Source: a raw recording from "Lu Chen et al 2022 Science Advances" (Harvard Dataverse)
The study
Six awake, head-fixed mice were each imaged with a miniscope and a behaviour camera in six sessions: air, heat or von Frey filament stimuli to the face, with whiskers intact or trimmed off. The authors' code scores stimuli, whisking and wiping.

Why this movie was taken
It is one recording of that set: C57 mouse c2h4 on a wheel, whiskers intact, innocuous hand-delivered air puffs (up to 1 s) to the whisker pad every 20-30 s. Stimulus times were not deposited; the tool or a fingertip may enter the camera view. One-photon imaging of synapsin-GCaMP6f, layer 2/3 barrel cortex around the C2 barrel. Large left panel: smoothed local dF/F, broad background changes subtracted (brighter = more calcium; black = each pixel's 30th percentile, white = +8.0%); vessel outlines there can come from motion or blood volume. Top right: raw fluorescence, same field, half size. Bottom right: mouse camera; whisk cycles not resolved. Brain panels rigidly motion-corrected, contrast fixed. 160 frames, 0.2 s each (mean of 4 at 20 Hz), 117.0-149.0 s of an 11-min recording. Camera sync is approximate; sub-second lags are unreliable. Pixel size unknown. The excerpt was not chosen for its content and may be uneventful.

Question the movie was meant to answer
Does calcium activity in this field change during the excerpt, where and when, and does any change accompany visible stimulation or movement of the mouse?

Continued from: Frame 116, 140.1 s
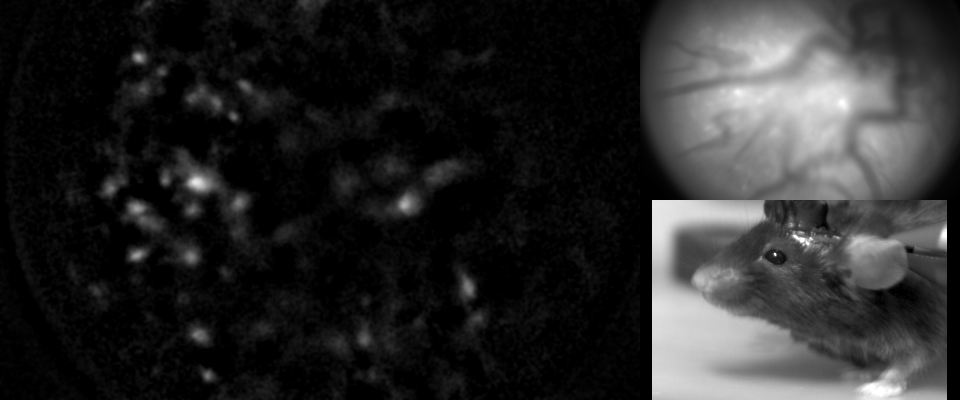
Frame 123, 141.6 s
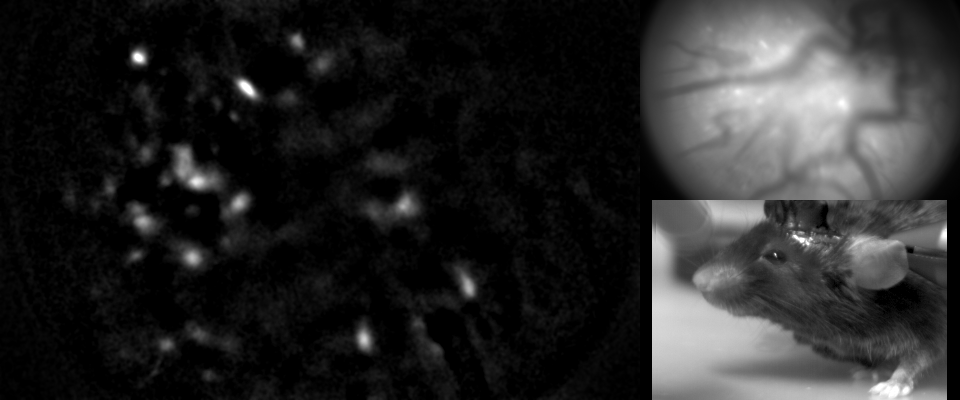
Barrel cortex concentrates its activity into fewer, stronger neurons just before a second probable puff. Two upper-edge sources, one just inward of the earlier chain's end, are already climbing at 140.1 s and become the strongest in the field by 141.2-141.6 s; both now show in raw fluorescence. The earlier chain-end cell stays faint beside its neighbour, so this is a different neuron. A cell beside the lower branch climbs more slowly, while another near the upper edge appears by 141.2 s. This growth over about a second suggests repeated firing.

Much of the cluster near the large vessel persists, but several members, the lower-edge cells and the cell right of centre dim. The oblique band is largely gone by 140.7 s, so it was probably neuropil or a vessel effect.

The fingertip or puffer enters at 141.2 s, and the eye narrows by 141.6 s, about 20 s after the previous probable puff. The strong risers began earlier, and the snout and forelimb shift at 140.1-140.5 s as they climb, so movement-related drive, arousal, whisking or ongoing activity fits better than touch. Vessel darkening near the lower edge at 141.4-141.6 s may reflect blood volume or motion.

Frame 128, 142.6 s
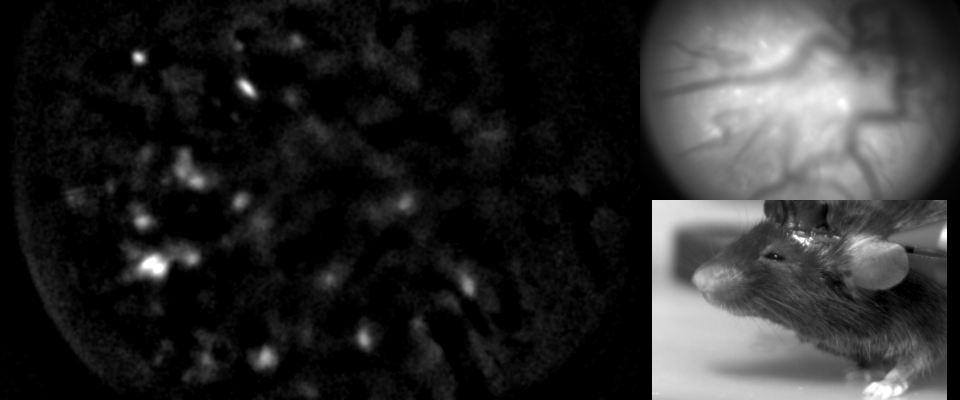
Barrel cortex responds around the second probable puff with a field-wide rise, then recruits a few neurons on top of its ongoing ensemble. The eye closes and the snout and forepaw blur at 141.8 s, as expected if air reached the face, and raw fluorescence climbs by about 8% from 141.6 to 142.2-142.4 s over tissue and vessels alike, again most strongly below the large vessel. This repeats the rise near 121.2 s and probably sums neuropil and out-of-focus cells, though a focus shift could contribute. The tool withdraws by 142.2-142.4 s.

Beside an already active cell in the cluster below the large vessel, a faint signal at 142.0 s grows steeply into one of the field's brightest sources by 142.6 s. Its two lobes suggest adjacent cells. A soma-sized source near the lower edge follows from 142.2 s, and a weaker one between it and the centre by 142.4-142.6 s. These local rises fit whisker input followed by continued firing, though the forelimb movement, whisking or arousal could contribute.

Earlier members, including the two strong upper-edge cells, slowly dim, so the puff does not re-drive everything already active. The stronger rim and dark lower vessels may reflect motion or blood volume, but these hardly explain the compact, steep risers.

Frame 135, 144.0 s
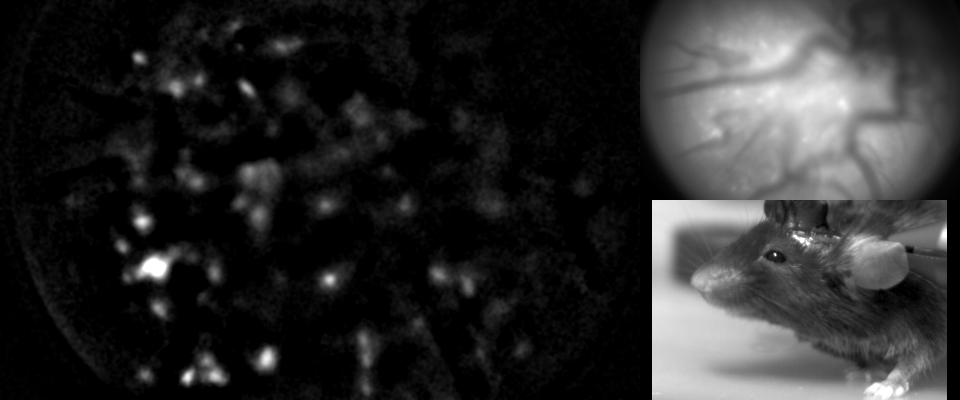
The barrel cortex response to the second probable puff widens from its first few cells into a staggered recruitment across much of the field. The steep riser below the large vessel stays among the brightest sources, suggesting continued firing. The weaker cell between the lower edge and the centre also keeps climbing. A patch below the vessel brightens from 142.8-143.0 s and resolves into several peaks by 143.6 s, probably neighbouring cells within active neuropil. A lower-edge cluster separates into compact sources, and an upper-edge pair and a central cell become distinct by about 143.6 s. The two earlier upper-edge cells dim, so the gain is selective.

The large vessel darkens against brighter tissue at 143.0-143.6 s, then its outline weakens. As the field-wide rise subsides, the vessels fall back close to their pre-puff level while tissue stays 3-4% above it, a weaker version of the phase after the first puff. It again peaks about 1.5 s after the eye closed, with the eye open and the forepaw largely settled. More light-absorbing blood fits the faster loss over vessels, though neuropil calcium or small brain motion may add to the contrast. Recruitment a second or more after the puff favours recurrent activity, arousal or whisking over the initial touch volley.

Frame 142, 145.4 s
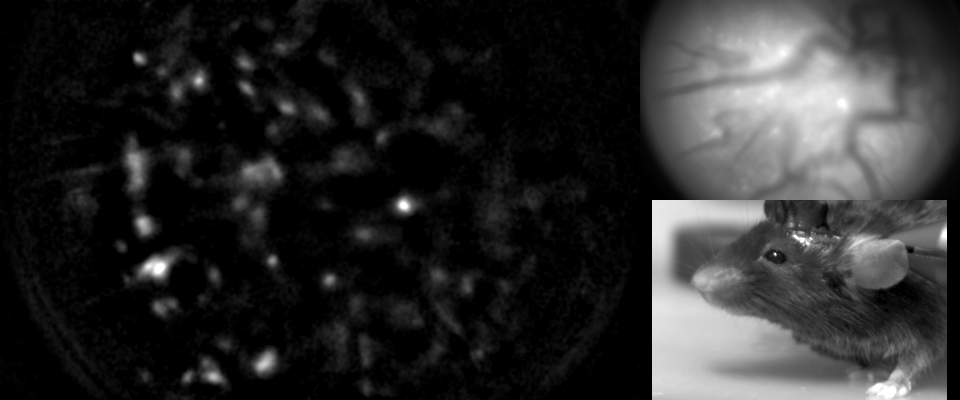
The widespread recruitment after the second probable puff is subsiding, while one neuron right of centre strengthens strongly. The steep riser below the large vessel, the lower-edge cluster and the cell between the lower edge and centre all dim in place, consistent with falling firing and calcium clearance. By contrast, the cell right of centre brightens from 144.2 s through 145.2-145.4 s and stands out in raw fluorescence, so it is probably firing repeatedly while its central neighbour fades.

A few smaller sources also join: one between the centre and the large-vessel cluster appears by 144.8 s, peaks near 145.0 s and already dims, while two near the upper edge sharpen to 145.4 s. These onsets come more than two seconds after the eye closure, too late for the initial touch volley; recurrent activity, arousal or unresolved whisking fit better.

A clear forelimb step at 145.0 s comes after the right-of-centre cell began to rise but accompanies the later upper-edge sharpening, so movement may drive part of it. Raw fluorescence also rises again, by about 2% in tissue and 4% over vessels between 144.0 and 145.4 s. This blood-volume or motion component probably helps shape the thin streaks, stronger rim and elongated patch above the cluster.

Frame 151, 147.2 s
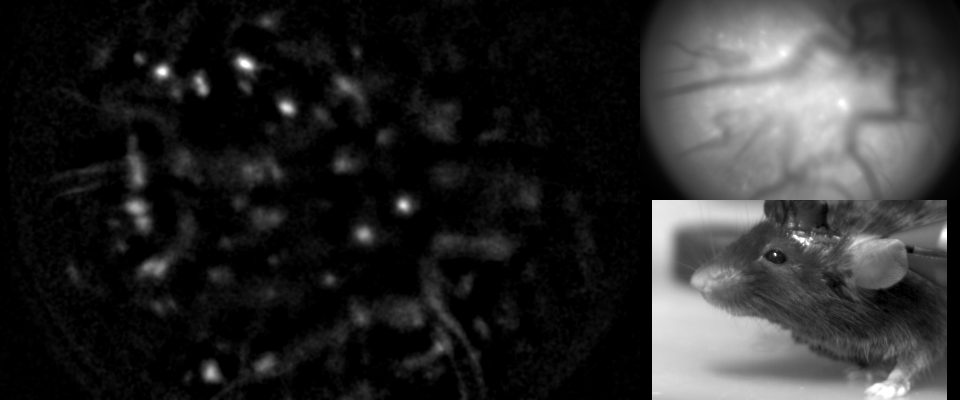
Barrel cortex passes its activity from the puff-associated cells back to an upper-edge ensemble. At least three upper-edge neurons, including one inward of the earlier chain, are brightening from about 145.4 s and are strong by 146.4-146.8 s. One of them was barely visible at 145.4 s and is still bright at 147.2 s, while a neighbour already dims. The close onsets but different durations suggest shared drive with cell-specific firing. The central cell also climbs until about 146.6 s, and a lower-edge neuron peaks near 146.2 s. Meanwhile, the steep riser below the large vessel and the cell right of centre dim in place, consistent with waning firing and calcium clearance.

Bands grow along the surface vessels from about 146.0 s and strengthen by 146.6 s, repeating the vessel brightening near 138 s. Reduced blood volume, falling surrounding fluorescence or motion could explain them; neuronal firing within vessels cannot.

No tool is visible. The cellular rises follow the forelimb step at 145.0 s, and smaller chest and snout shifts continue to 146.4 s, with another step at 146.8 s as a source below the large vessel's far end begins to brighten. Movement-related drive, whisking or arousal therefore fits better than a fresh puff.

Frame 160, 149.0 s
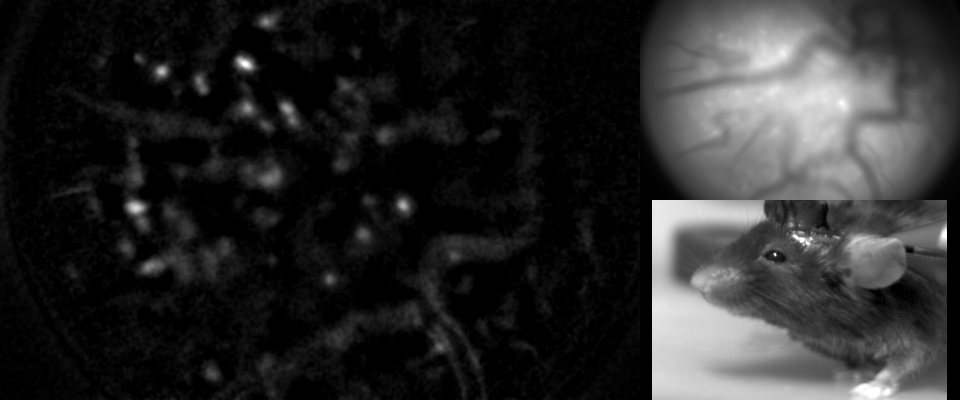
Barrel cortex ends the excerpt in ongoing turnover. Below the large vessel's far end, one lobe of a two-lobed source brightens sharply by 147.6 s, stays strong to about 148.0 s and then dims while its neighbour changes little. It lies nearer the vessel than the steep riser from the second puff, which keeps fading separately, so a different neuron has fired a fresh burst. Between the upper-edge neurons and the vessel, a new source emerges from 147.8 s. By 148.4 s another appears against a dimming upper-edge cell, making it look elongated. The brightest upper-edge neuron persists, but the central and lower-edge cells fade. A soft patch near the fading riser swells by 148.4 s and recedes, probably neuropil or deeper cells.

The vessel bands weaken by 147.8-148.0 s and return by 148.4 s out of step with these cells, favouring blood volume or slight motion.

With no tool visible and the mouse nearly still from 147.6 s until the forelimb moves at 148.8-149.0 s, the later onsets need no puff; the sharp riser began just after the step at 146.8 s. Across the excerpt, both probable puffs accompany a field-wide rise and selective local recruitment, but comparable ensembles also form without a tool, often alongside movement, so these two trials cannot isolate a touch response.

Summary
Layer 2/3 barrel cortex turns touch, movement and internal state into sparse, shifting firing. Whisker input arrives through brainstem, thalamus and layer 4; spikes admit calcium, which brightens GCaMP6f. At 117.0 s a few neurons stood above quiet tissue; an ensemble formed near 118 s, as the mouse moved slightly, and faded by 120.4 s.

At 121.2 s, with a tool beside the snout, the eye shut and the mouse moved. Raw fluorescence rose by nearly a tenth across the field by 121.6 s, and a local patch and compact group brightened. Vessels then darkened, deepest at 122.8 s, and selected neurons stayed active beyond 124 s. Lower-edge, central and upper-edge ensembles took turns from 127 to 138 s, and a larger cluster formed at 138.9-140.1 s, several of them alongside small movements.

At the second probable puff, the eye closed at 141.8 s, raw fluorescence rose by about 8%, a few cells brightened by 142.6 s, and recruitment widened to 144.0 s. Turnover continued to 149.0 s.

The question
Partly answered. Calcium activity clearly changes throughout, mainly in compact sources whose staggered courses are hard to explain by motion or blood volume. Both probable puffs coincide with the two largest field-wide rises, 121.0-121.6 and 141.6-142.4 s, strongest below the large vessel, with selective local recruitment. A blink and limb movement accompany both.

Between puffs, movement matters too: sources tended to brighten about 0.2-0.4 s after camera movement (rank correlation up to 0.46, above all time-shifted controls), though lags this short are unreliable. Ensembles near 118, 128, 133.7, 139 and 145.5 s accompanied or followed movement; those at 127.1, 130.9-131.9 and 132.3-132.9 s formed in a nearly still mouse.

In this mouse's trimmed-whisker session, two tool approaches also brought blinks and vessel darkening, and the second a similar raw rise; the first raw rise was smaller and began before the blink. With two trials, unseen airflow, unresolved whisking and approximate synchronization, the responses cannot be attributed to whisker touch.

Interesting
1. Vessels darkened against the tissue at 122.0-123.4 and 143.0-143.6 s, peaking about 1.5 s after each eye closure, and brightened near 138 and 147 s. After the first puff they fell about 3% below their pre-puff level while tissue stayed above, so dilation with more absorbing blood is likelier than neuropil calcium alone. The trimmed session shows it at least as strongly, pointing to arousal, movement or facial touch rather than whiskers alone. Test with calcium-insensitive fluorescence or haemoglobin reflectance, plus two-photon vessel diameters.

2. The two puffs engaged partly different cells: of 19 and 17 strongly rising sources, five were shared, where about two are expected by chance. Ongoing state, whisker position or inhibition might select responders. Confidence is low with two trials. Test with many timed, identical deflections, high-speed whisker tracking and interneuron-specific labelling.

3. A source right of centre brightened repeatedly (about 134.7, 140.7 and 145.2 s), always in the same place, while ensembles elsewhere changed over seconds. It is probably a recurrently recruited neuron. Test with cell extraction across the full recording, shuffled co-activity and two-photon imaging to confirm a single soma.

